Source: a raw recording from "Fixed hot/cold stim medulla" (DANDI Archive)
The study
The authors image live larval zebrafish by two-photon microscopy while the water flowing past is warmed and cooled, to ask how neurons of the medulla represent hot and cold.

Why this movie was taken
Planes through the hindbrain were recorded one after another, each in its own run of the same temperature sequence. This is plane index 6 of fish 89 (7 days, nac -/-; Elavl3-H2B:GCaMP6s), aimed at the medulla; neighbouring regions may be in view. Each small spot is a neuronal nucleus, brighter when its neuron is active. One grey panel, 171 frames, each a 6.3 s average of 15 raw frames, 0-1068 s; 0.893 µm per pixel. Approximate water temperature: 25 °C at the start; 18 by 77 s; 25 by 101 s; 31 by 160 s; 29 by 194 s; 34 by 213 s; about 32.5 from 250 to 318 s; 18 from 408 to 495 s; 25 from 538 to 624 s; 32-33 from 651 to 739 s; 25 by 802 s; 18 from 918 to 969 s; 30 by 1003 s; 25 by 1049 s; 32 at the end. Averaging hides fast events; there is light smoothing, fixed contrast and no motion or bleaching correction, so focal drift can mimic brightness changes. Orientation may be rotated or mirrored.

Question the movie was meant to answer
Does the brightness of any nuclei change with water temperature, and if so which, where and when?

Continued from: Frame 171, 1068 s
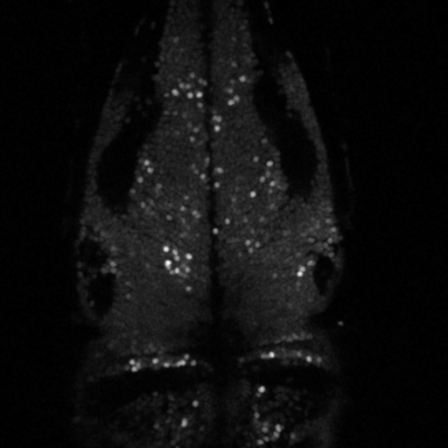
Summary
In this larva's hindbrain, thermal signals, probably relayed from trigeminal sensory neurons as in other zebrafish work, appear to engage a dense rostrolateral population on both sides. Its neurons were dim at 0 s, joined in during the first cooling (from about 25-44 s), peaked near the coldest water and faded by 126 s. They stayed almost silent through heating and through a 2 °C fall from 31 °C (160-194 s), then were recruited again from 339 s and 766 s. In those two coolings recruitment began near 29 °C, and release began at about 20 °C, so falling temperature matters as well as cold itself. During the holds at 18 °C (408-495 and 918-969 s) many cells weakened, but a core stayed active. The third response faded while the water only drifted near 25 °C (802-863 s) and surged at 867-892 s when cooling resumed, which is strong evidence for a rate-sensitive part.

Other neurons behaved differently. The lateral columns and part of the caudal medulla were active through much of the movie, and the columns brightened further in cooling. Oblique mid-hindbrain rows lit up in abrupt episodes (289, 314, 704, 741 and 760 s), several with tissue movement. Cerebellar rows rose near both cooling and warming steps, but not only then. Widespread bursts at 289, 911 and 986 s probably reflect movement, arousal or, at 911 s, strong cold.

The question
Partly answered: yes for cooling, not securely for heating. The rostrolateral neurons brighten bilaterally during each large cooling and dim on rewarming. The frames at 465 and 892 s show them active; those at 0, 239 and 1068 s show them quiet. Focus does drift with temperature, but it cannot explain this: surrounding tissue matches well between 490 and 867 s, and between 383 and 773 s, yet the population is bright only at 490 and 383 s. Changes within nearly still stretches agree: rises at 31-69, 364-383 and 867-892 s, and dimming at 496-509 and 967-980 s. Dim nuclei elsewhere brighten only slightly in cold, so the sensor's own temperature dependence is a minor part. The best heat candidate is a compact paramedian cluster that appears in each heating above about 29 °C (by 170, 647 and 1005 s, and again at 1062 s), but the focal plane recurs with it. Gap-edge cells are less consistent. Single-cell tuning needs motion-corrected traces.

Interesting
1. The cold-linked population is stronger on the same side in all three large coolings. This could be lateralised processing, uneven water flow or a tilted plane. I am confident of the difference, not its cause. Reversing the flow, imaging whole volumes and comparing fish would test it.

2. The paramedian cluster lies mainly on one side and returns with each heating. It was dim at 101-107 s in a fairly similar plane at 25 °C, which favours real warm drive, but no frame tests the same plane in the cold. It might carry heat input, or turning and swimming commands. My confidence is low to moderate. Volume imaging with tail and eye tracking, and randomised warming steps from different baselines, would separate these.

3. Caudal medullary neurons fire in a widespread burst at 911 s, near 19 °C, and much of the hindbrain does so at 986 s, near 23 °C, with smearing along the body axis. Other planes of this fish, recorded in separate runs, show bursts at 911 s (two of three compared) and at 992 s (clear in two of three). Temperature change therefore probably triggers them. The burst at 289 s came in steady warm water, so some are spontaneous. Whether the triggered ones are struggles, arousal or direct thermal responses is open. Tail tracking, and a paralysed fish with motor-nerve recording, would distinguish these.

